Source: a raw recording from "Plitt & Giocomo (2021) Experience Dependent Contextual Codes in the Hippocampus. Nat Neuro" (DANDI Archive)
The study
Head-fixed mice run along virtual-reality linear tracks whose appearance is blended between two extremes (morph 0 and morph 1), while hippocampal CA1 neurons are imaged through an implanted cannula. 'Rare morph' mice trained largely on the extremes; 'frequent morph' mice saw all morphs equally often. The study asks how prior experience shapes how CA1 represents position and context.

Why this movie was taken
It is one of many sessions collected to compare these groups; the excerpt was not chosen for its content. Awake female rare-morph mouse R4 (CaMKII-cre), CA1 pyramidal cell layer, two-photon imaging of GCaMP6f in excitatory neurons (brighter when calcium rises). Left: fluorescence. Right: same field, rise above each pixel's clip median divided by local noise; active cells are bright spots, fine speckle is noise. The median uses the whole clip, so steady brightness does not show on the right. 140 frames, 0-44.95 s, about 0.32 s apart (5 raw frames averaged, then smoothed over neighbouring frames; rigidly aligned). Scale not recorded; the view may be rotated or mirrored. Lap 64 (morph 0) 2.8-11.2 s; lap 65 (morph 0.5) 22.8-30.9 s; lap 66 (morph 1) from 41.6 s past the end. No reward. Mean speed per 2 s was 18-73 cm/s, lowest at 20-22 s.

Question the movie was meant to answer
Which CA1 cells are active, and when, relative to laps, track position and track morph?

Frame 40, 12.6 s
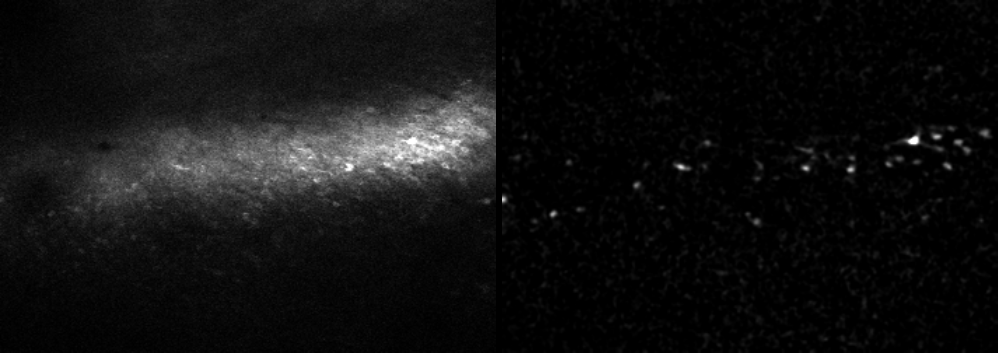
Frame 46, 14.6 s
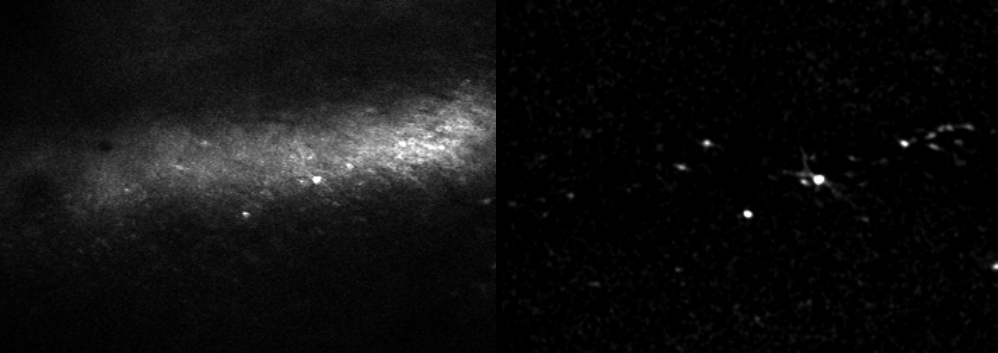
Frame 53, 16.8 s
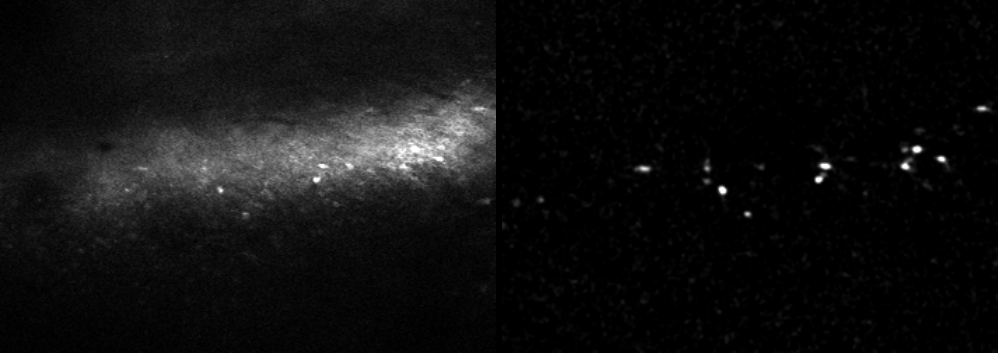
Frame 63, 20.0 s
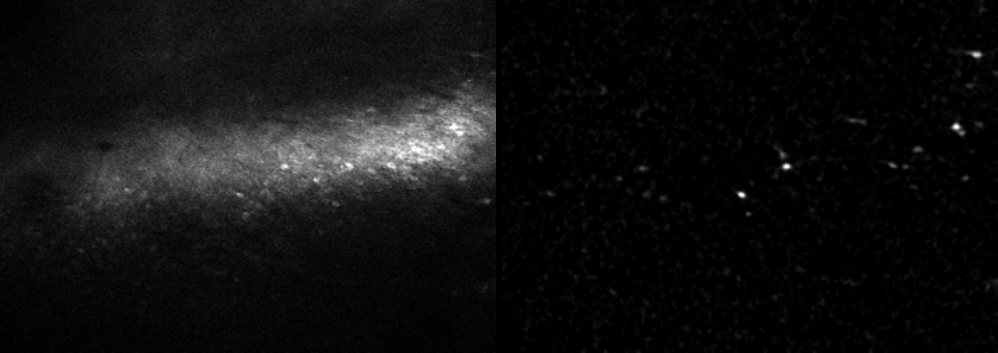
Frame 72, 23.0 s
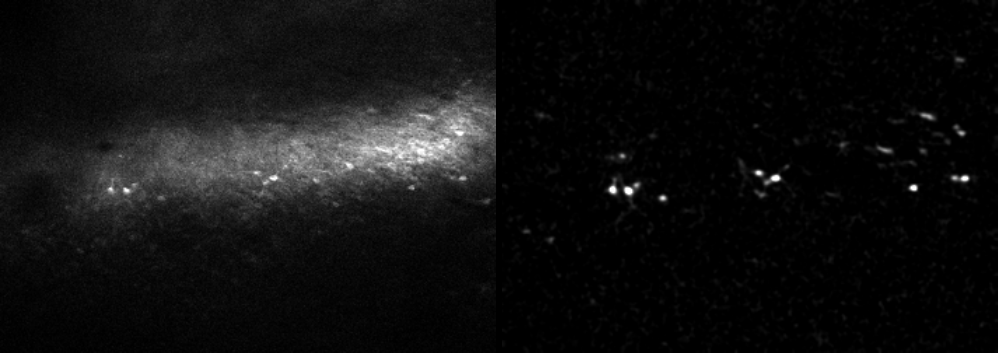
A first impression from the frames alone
Gap activity may start differently after each track and then converge on some of the same cells. The notes find early post-lap populations uncorrelated between the two gaps. Late in the gaps some cells return: the same bright-end soma is strong at 20.0-20.4 s and at 39.5-39.8 s, about 8.6-9.2 s after lap end and about 2-3 s before the next lap in both cases. A mid-layer soma also recurs, according to the notes. Inference: early gap activity could carry a trace of the track just left (morph 0 or morph 0.5), while late gap activity settles into a common state tied to elapsed time, distance run or expectation of the next lap. I do not know of this two-stage idea being tested, but it rests on two gaps and a few cells.

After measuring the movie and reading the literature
Two CA1 cells recur late between laps
In two long pauses between virtual-track laps a mouse's hippocampal activity was mostly different, and the apparent late meeting point rests on two or three of 28 shared cells, about what chance overlap could give.

What speaks against the idea comes first. The decisive tests, decoding the preceding track over all pauses and comparing long pauses after the same track, cannot be run on a 45-s excerpt with two complete long pauses. The tests that can be run mostly go against a late common state. The best match between the pauses is r = 0.27 and falls to 0.01 without three cells. Of 28 cells active in both pauses, three coincide late where shuffling expects one (p 0.051), and one of these is weak. A third pause-end does not match, nor does the only other long pause, in mouse F1.

Some evidence favours it. Similarity rises towards the next lap more than shifting each cell separately predicts (p 0.0003), and less clearly when the population is shifted as one (p 0.06). Without the two named cells the rise is p 0.02-0.04 with graded signals and 0.14-0.34 with events. I therefore leave it possible but unlikely.

What is seen is simpler. A bright-end soma fires at the same pixel at 20.4 and 39.8 s, and a mid-layer soma at 20.4 and 39.1 s. The early populations are uncorrelated. The measure is able to find a repeat: the starts of laps 65 and 66 match at about 0.5.

Two other sessions of this mouse show the same field. Of cells that preferred pauses here, 22 of 41 and 34 of 58 do so there, against 4 of 44 and 6 of 63 of lap-preferring cells; at matched speed, 21 of 42 and 24 of 59 against 6 of 44 and 6 of 63. Half do not, one session is weak against a shifted timetable, and the bright-end soma peaks in a lap in one session. The mid-layer soma has its maximum in a pause in three of three sessions, including pauses of about 2 s, so it is not simply a nine-second clock. This concerns one mouse.

The early trace is plausible but is not shown by this clip, where the two preceding laps already use different maps (r = -0.11). In three of four movies with usable short pauses, activity repeats better after some pairs of tracks than others, and this survives removing the top three cells. New onsets alone show a smaller contrast, and F1 contradicts it. Carry-over, drift and reward remain.

Between-lap activity as its own CA1 segment is in print (PMC11964937), as are cue-specific delay sequences (PMC12588557). The source paper could not be read. Frame smoothing can inflate coincidences, and the excerpt is the chief limit. Cause and mechanism are untested.

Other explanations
1. A common late-gap state (expectation, elapsed time or distance): about 15-20%. For: rise p 0.0003 under per-cell shift; 3 late coincidences against 1.0 expected (p 0.051); distance similar at the peaks (589 and 542 cm). Against: carried by two cells, third gap-end does not match, F1 does not show it. The three variables cannot be separated with gaps of 11.6 and 10.7 s.
2. Early gap as a trace of the track just left: about 50% as a general property; this clip cannot test it, because it has no two long gaps after the same track. For: short gaps repeat after some pairs of tracks and not others. Whole gap r, and without the top three cells: R4 530, 0.66-0.85 (0.55-0.68) among three gaps after 0.75/0.5/0.5, but 0.20-0.22 (0.13-0.15) with the gap after 0.25; R4 529, 1 against 0.75 0.48 (0.35), with 0.25 -0.05 and -0.11; R1, 0 against 0 0.71 (0.58), 1 against 0 0.14-0.18 (0.05-0.09). Against: with new onsets only, +0.6-1.9 s, the contrast shrinks: 0.63-0.87 against 0.36-0.41 in 530 (random-window 95th percentile about 0.5), 0.65 against 0.33-0.36 in R1, and 0.26 against -0.09 to 0.00 in 529. In F1 two gaps after morph 0.5 do not match (-0.03), while the short gaps after 1 and 0.5 match early (0.35; onsets 0.00). Calcium carry-over, drift and the few pairs are not excluded. In the main clip the preceding laps already use different maps (lap 64 against 65 r -0.11).
3. Reward outcome: the long gaps follow unrewarded laps, short ones mostly rewarded laps. Same outcome for both main gaps, so it does not explain their difference, but it confounds long against short.
4. Noise, neuropil or motion for the two somata: under 5% (same pixels).
5. Speed: unlikely for the late match; speed was 18 cm/s at 20-22 s and 68 cm/s at 38-40 s.

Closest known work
Nearest: PMC11964937 (opened), Learning produces an orthogonalized state machine in the hippocampus: CA1 imaging on two virtual tracks with a 2-s dark teleportation. Same: between-lap activity is its own segment linking trials; the maps of the two trial types separate over training but stay correlated at track start and end. Differs: fixed 2-s gap, no long gap after unrewarded laps; no time course within a gap in the passages read. Left as new here: only the untested idea of a trace fading into a common state during a long gap.
PMC12588557 (passages opened): odour-specific CA1 sequences tile a delay, with more cells before the expected second odour on short trials. Same: cue trace plus expectation. Differs: odour memory task; trace lasts the whole delay.
PMC10712950 (passages opened): time and distance cells in treadmill runs. Same kind of code; does not concern the track just left.
PMC12411278 (abstract only): mentions pyramidal odour-specific sequences through a delay.

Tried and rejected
Population convergence late in the gaps, aligned to lap end and next lap, with per-cell and rigid nulls and four ROI thresholds: lost or marginal without two cells. Shuffled peak times: 3 late coincidences against 1.0 expected, p 0.051. Third gap-end: no match. F1 long gap against its short gaps: r -0.18 to 0.05 throughout. Late-gap cells as a special class in other sessions: no consistent difference. Speed and baseline as causes of gap preference: it remains, weaker at matched speed. Not possible here: decoding over all laps, long gaps after the same track, rewarded against unrewarded gaps of equal length. First session registration failed on a software argument, redone by template matching. Two last searches were refused.
Raw data handling: 5-frame averaging and 1-2-1 smoothing widen transients to about a second and can inflate chance coincidences in time; projection plays no part (single plane, as far as the record says); the 45-s excerpt limits the sample to two complete long gaps and part of a third and is the main weakness. The clip median lowers signals of cells active for most of the clip; ROIs were taken from the same clip, which biases overlap counts.

